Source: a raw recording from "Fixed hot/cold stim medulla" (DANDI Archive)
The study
Live larval zebrafish are imaged by two-photon microscopy while the water flowing past them is warmed and cooled, to ask how neurons of the medulla represent hot and cold stimuli. Optical planes through the hindbrain are recorded one after another, each during its own run of the same temperature sequence.

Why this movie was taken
It is one plane (index 10) of many, from fish 88 (6 days post fertilisation, nac -/-; Elavl3-H2B:GCaMP6s), and was not chosen for what it shows. It is aimed at the medulla, but neighbouring regions may be in the field. The indicator is in neuronal nuclei: each small spot is a nucleus, brighter when its neuron is active. One grey panel, 0-1068 s, 171 frames, each a 6.3 s average of 15 raw frames, so faster changes are blurred; 0.893 µm per pixel. Light smoothing, fixed contrast, gamma 0.75; no motion or bleaching correction. Speckle is photon noise, the focal plane can drift slightly, and orientation may be rotated or mirrored. Approximate temperatures: about 24.6 °C to 25 s; 18.6 at 78 s; 25.1 at 102 s; 24.0 at 136 s; 30.7 at 161 s; 28.6 at 195 s; 33.9 by 224 s; about 32.2 at 250-319 s; about 18 at 415-497 s; 25.1 at 542-626 s; about 32 at 656-742 s; 25.4 at 806 s; about 18 at 919-970 s; about 29 at 1005-1021 s; 25.2 at 1051 s; 30.0 at 1068 s.

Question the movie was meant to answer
Do any nuclei in this plane change brightness with water temperature or its changes, and if so which, where and when?

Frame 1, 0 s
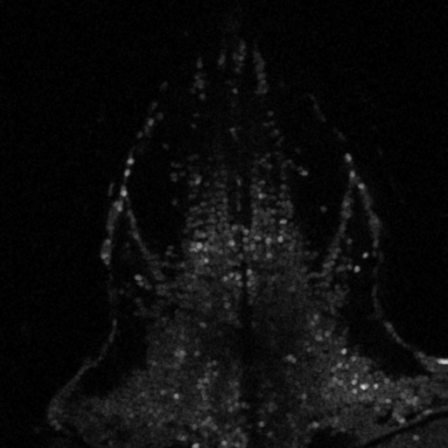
The system is the hindbrain of a 6-day-old zebrafish larva, where temperature signals can be turned into swimming commands. In other larval work, trigeminal and other somatosensory neurons detect water temperature and pass it to hindbrain circuits, whose cells report its level or rate of change and influence reticulospinal and motor output. Here H2B-GCaMP6s sits in neuronal nuclei, so calcium entering during firing brightens a nucleus, with a lag and decay of seconds. The experiment will cool and warm the water to ask which nuclei follow heat, cold or their changes.

The neurons flank a dark midline, in rows along the tapering end, which is probably caudal medulla, and packed more densely where the tissue broadens, probably rostral hindbrain. Dark territories between cell groups are probably neuropil, which a nuclear indicator leaves unlit.

At about 24.6 °C, before the first cooling, most nuclei are dim and a scattered minority are bright: beside the midline in mid-hindbrain, and in a lateral cluster of the broad region that stands out on one side only. This may be ongoing activity, but expression differences or a tilted plane could produce the same pattern. One frame cannot separate them, so this serves as the baseline.

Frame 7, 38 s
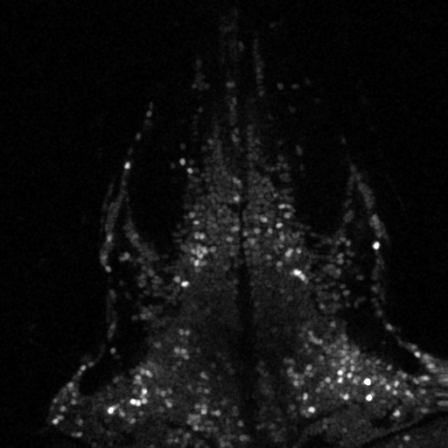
As the water begins to cool after about 25 s, neurons on both sides of the broad, probably rostral hindbrain become more active. Scattered nuclei in both lateral territories brighten from 25 to 38 s, while many neighbours stay dim, so this is not a uniform signal rise. Cold-sensitive input, probably relayed from trigeminal neurons, could recruit such a subset early in the ramp, but a single cooling cannot exclude spontaneous activity or arousal.

Some cells were active too early to be explained by cooling: a pair at the lateral edge of mid-hindbrain and two nuclei in the broad region are already bright by 19 s. By 38 s isolated cells in the peripheral strips on both sides also light up; their identity is uncertain.

The tissue moved relative to the focal plane, mostly in the first 6–19 s, so nuclei cannot be matched safely to the first frame. The one-sided cluster noted earlier now has active counterparts opposite, so that asymmetry was not fixed.

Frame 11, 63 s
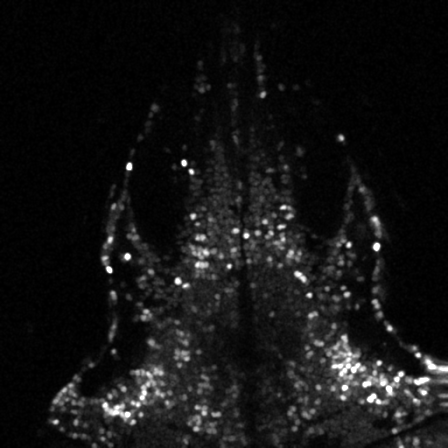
As the water falls toward its minimum near 78 s, neurons in the lateral territories of the broad, probably rostral hindbrain increase their activity together on both sides. Their nuclei brighten step by step from 38 to 63 s, with more neighbours joining, so one-sided drift is an unlikely cause. This gradual build-up fits neurons that follow falling or low temperature, probably through relayed cold-sensitive input; slow nuclear calcium would smooth it further. The two possibilities cannot be told apart until the water rewarms.

Mid-hindbrain neurons join more sparsely: a pair toward the caudal end is strongly bright by 44 s, while one nucleus at the midline and several lateral ones brighten mainly at 57–63 s. Many caudal row neurons remain dim. Cells in the peripheral strips also brighten, some only after 50 s.

Cooling can itself brighten the indicator or slow calcium clearance, but that alone would not readily explain such selective recruitment. Arousal remains possible.

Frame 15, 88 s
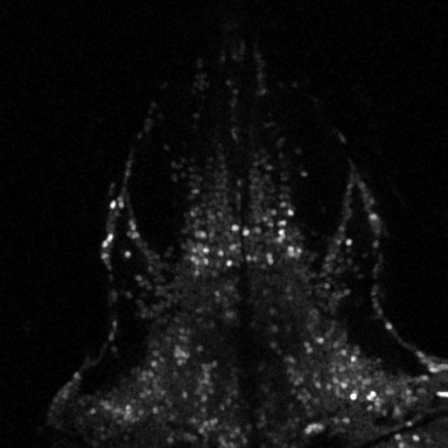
The lateral populations of the broad, probably rostral hindbrain stay strongly active on both sides until about 75 s, then fade from 82 to 88 s as the water rewarms from its minimum near 78 s. Fading while the water is probably still cooler than baseline would suit neurons driven by falling temperature, or ones whose cold drive is withdrawn as soon as warming starts.

The first part of this decline occurs in recognisable cells: most of the lateral nuclei bright at 63 s can still be found at 82 s, by then roughly a third dimmer than at 75 s, so reduced firing is the likely cause. By 88 s only about half can be found, as the tissue shifts and other nuclei enter. The mid-hindbrain pair toward the caudal end and an isolated peripheral cell dim together by 75 s and are gone by 82 s, and different nuclei appear nearby by 82–88 s. Thermal expansion of the mount, or slight movement of the larva, could contribute.

Two mid-hindbrain nuclei flanking the midline and several of their lateral neighbours remain bright, so the signal loss is not uniform; they may have longer-lasting activity or simply stay in focus. The next cooling should help separate these.

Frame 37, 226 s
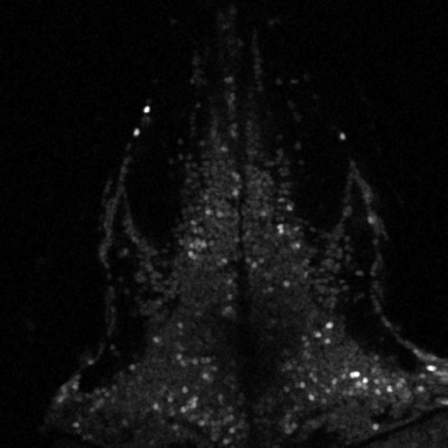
Some neurons in the lateral, probably rostral hindbrain now respond repeatedly around warming, then quieten while the water stays warm. Their territory, most strongly on one side, gains bright nuclei from 94 s as the water rewarms, holds them to about 119 s, and is active again at 157 s near 30.7 °C and at 220–226 s near 33.9 °C. It is mostly dim at 132, 182 and 201 s, although the last two are warmer than 113 s. This suggests sensitivity to rising temperature with adaptation, rather than to absolute warmth; arousal or swimming evoked by each ramp is an alternative.

A brief, wider recruitment joins the last ramp: a mid-hindbrain group on the flank opposite the stronger lateral side lights up at 214–220 s and is mostly dim again by 226 s. One mid-hindbrain nucleus beside the midline follows the first two warmings but answers only weakly at 226 s, while a midline nucleus peaks at 201 s instead, so recruitment is selective. A few peripheral cells brighten at 157 or 226 s; their identity is unclear.

The tissue shifts with these ramps, and 113 and 132 s match only partly. The safer evidence is 157–170 s, when the same nuclei stay recognisable while most lose their brightness, and 214–220 s, when many gain it in well-matched tissue. The new lateral cells at 88 s may therefore have included warming-activated neurons, not just a focal change.

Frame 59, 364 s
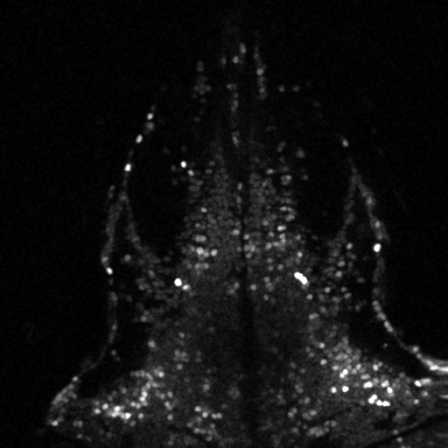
Neurons of the lateral, probably rostral hindbrain are mostly quiet during the warm plateau, then are recruited on both sides as cooling begins. The cluster active at 226 s has dimmed by 251 s, though scattered neighbours are still bright at 239 s and the tissue shifts over the same seconds, so this supports adaptation only weakly. The territory stays mostly dim to about 307 s at about 32 °C. One midline mid-hindbrain nucleus is bright at 251 s and declines, and a lateral pair is active only briefly near 270 s.

A few lateral nuclei on the stronger side brighten by 314 s, at or just before the plateau's end, so they may be spontaneous; more join on both sides by 339 s, and by 364 s both hold dense active groups, repeating the first cooling. The water was probably still near 29 °C at 339 s, so falling temperature explains this onset better than absolute cold; arousal remains possible.

By 364 s lateral mid-hindbrain pairs and scattered peripheral cells are also strongly bright. The tissue shifts more after 339 s, so this last jump is partly uncertain, but the earlier recruitment occurred in similar tissue.

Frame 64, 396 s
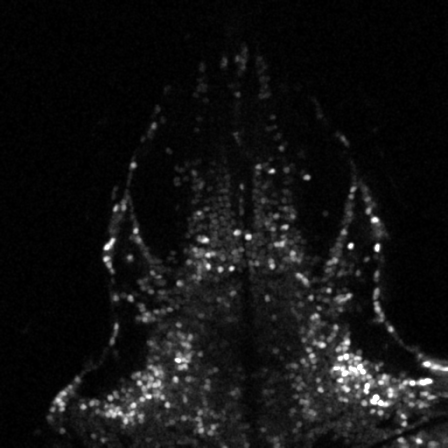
Neurons of the lateral, probably rostral hindbrain are recruited further on both sides as the water falls toward about 18 °C. Between 364 and 396 s the active groups become denser and spread caudally along each flank, most strongly on the side with the brightest cluster. This second build-up suits neurons driven by falling or low temperature; the coming cold plateau should tell these apart.

In mid-hindbrain, different cells take over. Two nuclei flanking the midline become strongly bright by 377–383 s and stay so, resembling the pair that remained bright at 88 s, so they may respond late in cooling. A short row near the caudal edge of the dark neuropil-like zone follows from 383 s. The bright lateral pairs fade, as does a nucleus farther caudal, gone by 377 s.

Such fading could mean transient responses to early cooling, but the plane drifts gradually here, as in the first cooling, so cells may simply leave focus. New peripheral cells are equally uncertain.

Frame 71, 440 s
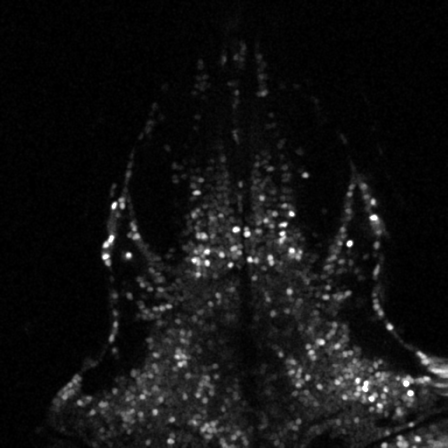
Neurons of the lateral, probably rostral hindbrain stay strongly active on both sides to about 415 s, then quieten as the water settles near 18 °C. Their densest cluster, on the stronger side, fades by 427 s and further by 440 s, and the opposite territory fades too, without rewarming. This favours a response to falling temperature that adapts once cold becomes steady, over simple tracking of cold; a few nuclei there remain bright and may signal cold itself.

Mid-hindbrain neurons behave differently. The two nuclei flanking the midline remain bright throughout, and more nuclei brighten beside and lateral to them by 427–440 s, so the fading is not a global loss of signal. They probably carry a slower or more sustained cold-related signal, or arousal.

The plane drifts after 415 s: parts of the row near the neuropil-like zone are replaced by different nuclei, so some of this recruitment, and part of the lateral decline, may be focal change.

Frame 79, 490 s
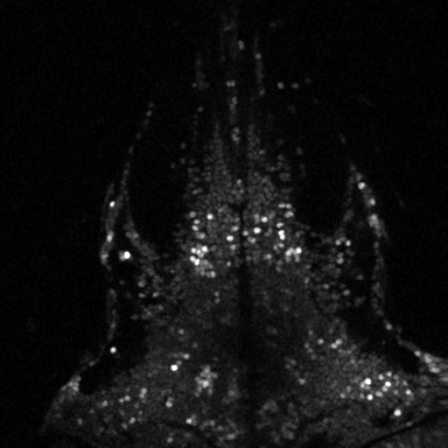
Neurons of the lateral, probably rostral hindbrain continue to adapt while the water stays near 18 °C. Most of their nuclei on both sides dim further by 490 s. A sparse bright minority remains, densest on the stronger side, and could report cold itself.

Mid-hindbrain neurons sustain their activity on both sides, next to the neuropil-like zone, and briefly intensify. At 471–477 s their average signal rises by about a quarter to a third over 465 s, with smaller rises in the lateral territories and caudal rows, then eases by 490 s. The same tissue stays in view and the water temperature is steady, so this is probably a burst of activity, perhaps arousal or attempted swimming, on top of a cold-related level. The split between a fading rostral and a persistent mid-hindbrain population otherwise holds, as expected if cooling and steady cold engage partly different cells.

The midline-flanking pair, however, fades by about 465 s as neighbours appear, and a compact medial rostral group on one side brightens from 465 s. The plane drifts gradually here, exposing dense dim caudal nuclei, so these exchanges may be focal rather than neural.

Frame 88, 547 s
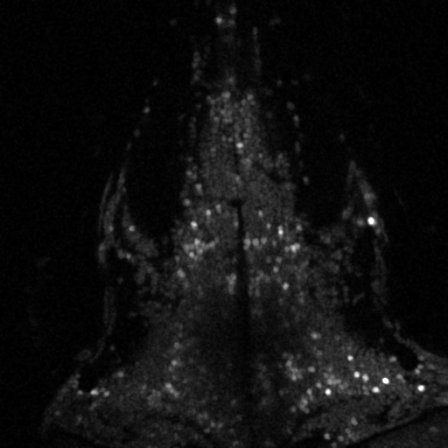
Mid-hindbrain neurons lose their sustained activity as the water rewarms from 18 °C toward 25 °C. Most of their bright nuclei on both sides, and the medial rostral group, dim progressively from 503 to 515 s, while the surrounding tissue stays recognisable. This supports a steady cold-related drive that warming withdraws. The background dims slightly too, so indicator warming may add to the fall, but two pairs on one flank outlast their neighbours.

In the lateral, probably rostral hindbrain, the stronger side weakens by 515 s, then holds a compact, intensely active cluster at 528 s while the opposite territory stays weak. By 540 s the bright nuclei are more scattered. This resembles the earlier warming responses, and here the water was probably still below 25 °C, which favours rising temperature over absolute warmth. The plane shifts between 515 and 528 s, however, so some cells may have entered focus.

At 547 s neurons of the caudal rows, usually silent, and of the mid-hindbrain on both sides brighten together: the average caudal signal rises by about a third in one step. Their nuclei are slightly smeared, so the larva probably moved. A widespread burst of activity accompanying attempted swimming would explain both; tissue entering focus probably adds some of the new nuclei.

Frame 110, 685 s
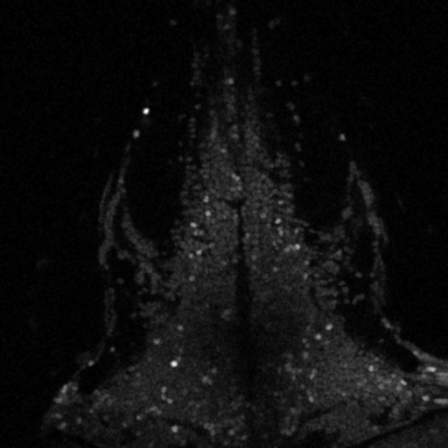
A brief burst of activity sweeps through the whole hindbrain while the water is steady near 25 °C. At 553 s lateral rostral neurons on both sides, mid-hindbrain neurons and the usually silent caudal rows brighten together, to about 1.6–2.1 times their average signal at 540 s. The burst decays through 559 s and is over by 565 s. The tissue also shifts, and temperature is not changing, so this probably reflects arousal or attempted swimming rather than thermal coding.

Neurons of the lateral, probably rostral hindbrain then respond to warming again and adapt. The cluster on the stronger side is weak from 565 to 616 s, is strongly active at 641 s as warming toward 32 °C proceeds, is most widespread at 653–660 s, and has largely faded by 685 s although the water stays warm. The tissue at 641 s closely matches that at 565 s, and at 182 s when the water was as warm but cooling; the cluster was weak both times, which favours rising temperature over focus or absolute warmth. The opposite side joins only sparsely.

Mid-hindbrain neurons on both flanks brighten strongly at 653–660 s and weaken by 672 s, so the warming response extends there. This first dimming occurs in well-matched tissue and is convincing as a neural decline, though brief arousal could also explain it; the further loss by 685 s may be partly focal.

Two caudal midline nuclei are bright in turn during the 25 °C plateau, and a compact rostral group opposite the stronger side appears around 600 s, probably through spontaneous activity or focal drift. One peripheral cell stays bright at 685 s; its identity is unknown.

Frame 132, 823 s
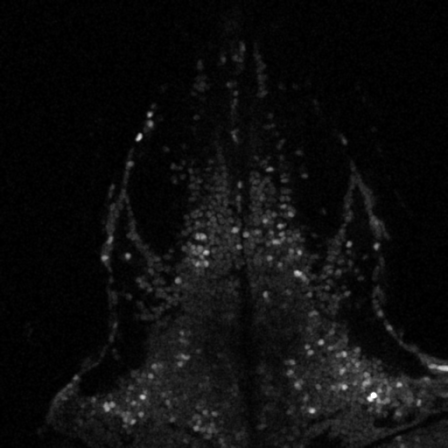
Neurons of the lateral, probably rostral hindbrain respond strongly to cooling from warm water. They stay mostly quiet on the 32 °C plateau to 729 s, then are recruited on both sides from about 754 s, shortly after cooling starts. Their groups thicken through 779 to 798 s and thin by 823 s, soon after the water reaches about 25 °C. Recruitment begins while the water is still near 30 °C and fades at about 25 °C, so falling temperature explains it better than absolute cold, with adaptation as the fall slows or ends. The quiet at 591–616 s, also near 25 °C, is no fair comparison because largely different tissue was then in focus. Arousal remains possible.

Mid-hindbrain cells follow a similar course: a pair on one caudal flank brightens from 754 s, and nuclei at the neuropil-like edge on both flanks peak around 798 s. One edge pair remains recognisable but much dimmer at 823 s, so its decline is probably neural. Similar losses in earlier coolings may therefore have been partly transient activity, not only focal drift. The midline-flanking nuclei, by contrast, are in focus at 798–804 s but stay dim after this cooling to only about 25 °C. Several peripheral cells, identity unknown, brighten and dim alongside.

The plane shifts between 754 and 779 s, so some newly bright cells may simply have entered focus.

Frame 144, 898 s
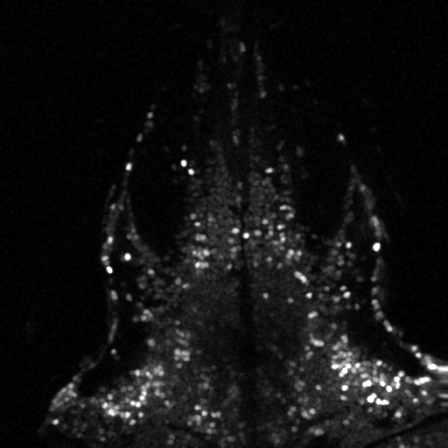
Neurons of the lateral, probably rostral hindbrain finish adapting, then respond to cooling again. Both sides fall nearly quiet from 836 to 861 s, when the water was probably near 25 °C. A few nuclei brighten at 873 s, dense groups join by 886 s, and activity is strongest at 898 s as the water heads toward 18 °C. Recruitment from both warm and neutral starting points favours sensitivity to falling temperature over a fixed cold threshold, though arousal could still contribute.

Mid-hindbrain neurons join in sequence. The neuropil-edge pair, faded by 836–861 s, is bright again at 873 s; the caudal flank pair follows at 886–898 s, as do several peripheral cells of unknown identity. Midline-flanking nuclei strengthen by 898 s, again late in cooling, while most caudal row neurons stay dim.

The tissue stays well aligned throughout, so this is the clearest evidence yet that the same cells switch off and on with cooling, rather than drifting through focus.

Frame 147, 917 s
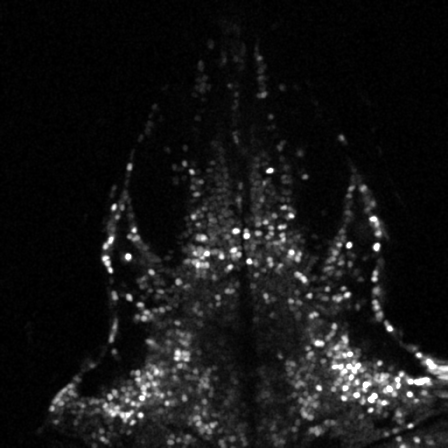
The cooling response passes from early to late cells as the water nears 18 °C. Neurons of the lateral, probably rostral hindbrain stay strongly active on both sides, with more nuclei filling in between the bright ones through 917 s. Their adaptation has therefore not begun, consistent with cooling having only just ended.

In mid-hindbrain, the caudal flank pair, recruited at 886–898 s, weakens from 905 s and is dim by 917 s, while the neuropil-edge pair holds to about 911 s, then eases. Meanwhile the midline-flanking nuclei strengthen, a third beside the midline lights up from 911 s, and lateral groups near the neuropil-like zone brighten. This repeats the late recruitment seen at 377–440 s, suggesting that some cells signal early cooling and others integrate it or report cold itself.

The plane drifts slightly, with caudal nuclei and fine structures changing, so focus probably contributes to the flank pair's loss and to some new cells.

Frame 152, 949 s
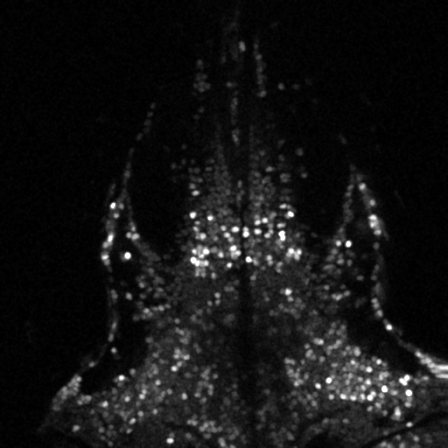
Neurons of the lateral, probably rostral hindbrain adapt again once the water settles near 18 °C, while mid-hindbrain neurons take up the sustained response. On both sides the rostral groups stay bright to 924 s, then dim stepwise from 930 to 949 s without rewarming. Because nuclear calcium clears slowly, their firing probably dropped sooner, near the end of cooling. A bright minority persists toward the outer and rostral edge of the stronger side, and may signal steady cold.

In mid-hindbrain, the midline-flanking nuclei and their third neighbour stay bright throughout, and lateral groups on both flanks strengthen, mainly from 936 s. The neuropil-edge pair is lost by 936 s, and one bright caudal nucleus fades by 942 s.

This repeats the split at 427–440 s, so a phasic cooling population and a slower or tonic cold population look more likely than arousal. The plane drifts slightly, replacing some cells, but opposite changes in neighbouring regions argue against focus or bleaching alone.

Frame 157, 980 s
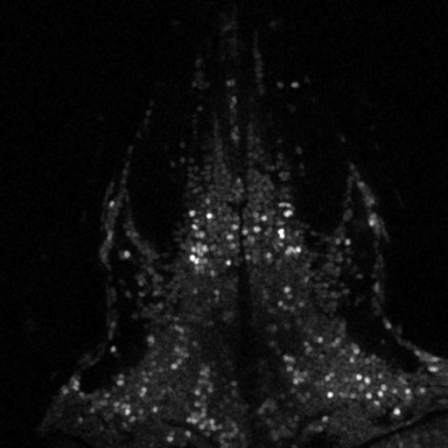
Neurons in both cold-responsive regions lose activity late in the 18 °C plateau and as rewarming begins after about 970 s. In the lateral, probably rostral hindbrain, the stronger side holds its bright nuclei to 961 s, then thins from 967 to 980 s, leaving a scattered minority. Mid-hindbrain midline-flanking nuclei weaken from 967 s and are faint by 980 s, whereas lateral groups near the neuropil-like zone outlast them, dimmer but recognisable on both flanks. The first losses probably reflect adaptation or drift, since they precede the approximate start of warming; the steeper fall at 974–980 s suits withdrawal of cold drive, as at 503–515 s.

Peripheral cells and strips dim too, so indicator warming or focal change contributes, and the caudal nuclei again shift in appearance. A medial rostral group opposite the stronger side becomes clearer from 967 s, resembling the late-cold group at 465 s, but repeatable drift could explain both. No strong warming-evoked recruitment is visible yet.

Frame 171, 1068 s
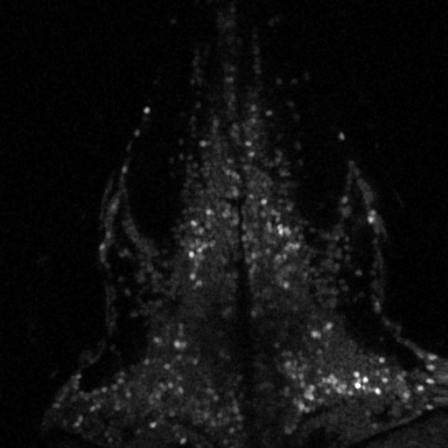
Neurons of the lateral, probably rostral hindbrain respond to both final warmings, quietening in between. On the stronger side a compact cluster is intensely active by 986–993 s, as the water climbs from 18 °C toward 29 °C, stays bright at 1011 s and thins to a few nuclei by 1024 s. It is widely active again at 1068 s, after rewarming from about 25 to 30 °C. Fading by 1024 s, when the water was probably still near 29 °C, supports a response to rising temperature with adaptation; one nucleus outlasts the others to 1055 s. The opposite side joins only weakly. Mid-hindbrain lateral groups also weaken and partly recover, but the midline-flanking cold-active pair does not clearly return.

The cooling between warmings recruits few lateral cells. It was about as fast as the earlier ones, near 0.13 °C per second, but brief, and the water stayed above 25 °C. Rate alone therefore does not set the response; the size or duration of the fall, the temperature reached, or the plane in focus may matter. Two caudal midline nuclei are bright at 1037–1055 s and dim by 1068 s, resembling those seen near 25 °C earlier.

Motion blurs 993 s and the tissue shifts with temperature, so focus may explain the midline pair. Mid-hindbrain and caudal neurons also brighten briefly at 1011 s, so some activity may be arousal. But similar tissue at 1011 and 1068 s supports repeated activation of the warming cluster.

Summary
In other larval work, somatosensory neurons pass water temperature to hindbrain circuits that extract its level and rate of change to guide swimming. Here, H2B-GCaMP6s reports two main patterns. Lateral neurons of the broad, probably rostral hindbrain responded during cooling on both sides (38–75, 320–415, 754–798, 873–924 s), more strongly as the water grew colder, then mostly quietened on the 18 °C plateaus (427–490, 930–980 s). A cluster there, strongest on one side, became active around warming (94–119, 157, 220–226, 528, 641–660, 986–1011, 1068 s) and faded while the water stayed warm. Mid-hindbrain neurons were slower: midline-flanking and lateral groups strengthened late in cooling to 18 °C (377–440, 898–949 s), and many persisted in cold until rewarming (503–515, 974–980 s). Some also brightened with warming. Caudal row neurons showed little temperature response, but joined a hindbrain-wide burst at 553 s in steady 25 °C water. Such a circuit could signal both that temperature is changing and that it remains cold, with arousal or swimming superimposed.

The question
Largely yes by region, less so by cell. Lateral rostral neurons followed falling temperature (898 s): most of the same nuclei were bright at 63 and 898 s, and much dimmer at 804 s, near 25 °C. The midline-flanking nuclei were in focus but dim at 804 s and bright at 917 s, so cooling alone did not suffice; the temperature reached or the duration of cooling mattered. A cluster on the stronger side was active at 641 s during warming, but weak in matching tissue at 182 and 565 s. Adaptation is best supported at 917–930 s and 157–170 s, when tissue stayed matched while signal fell. Comparing only matched frames, mid-hindbrain signal rose by about half per 10 °C of cooling but caudal rows by under a tenth, so a uniform effect of cold on the indicator is not enough.

Limits remain. Tissue shifted by several micrometres and in depth, following recent temperature change, so focus and rate sensitivity are partly confounded. Swimming was not measured, and pure cold coding is not proven. I saw no convincing population sustained by steady warmth. In another plane of this fish, lateral neurons also followed cooling on both sides; in two other fish, cold-related lateral groups appeared too.

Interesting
1. Cooling recruited cells in sequence: a caudal flank pair at 886–898 s dimmed by 917 s as midline-flanking nuclei strengthened, resembling the order at 364–396 s. Cooling from 32 to 25 °C recruited the early cells without the late ones, so later cells may need colder water or integrate earlier input. Moderately sure; drift contributes. Test with volumetric imaging, ramps of different speeds and depths, and ablation of early cells.

2. The hindbrain-wide burst at 553 s, and a mid-hindbrain one at 471 s, came in steady water. Other planes and fish had comparable bursts at other times, so these are probably arousal or swimming and could contaminate ramp responses. Fairly sure they are not thermal. Test by recording tail movement or motor nerves.

3. The warming response was stronger on one side, whereas strong cooling recruited both. This could be true lateralisation, but a tilted plane could equally cut different depths. Low confidence. Test by comparing both sides through all planes and across fish, including remounted ones.

4. Peripheral strips also brightened in cold (898 s), and isolated cells near warm peaks; one outer spot appears at matching positions at 226 and 1068 s. They could be sensory neurons or other skin-associated cells that respond directly, or merely enter focus. Low confidence. Test with cell-type markers and a calcium-insensitive nuclear reference label.

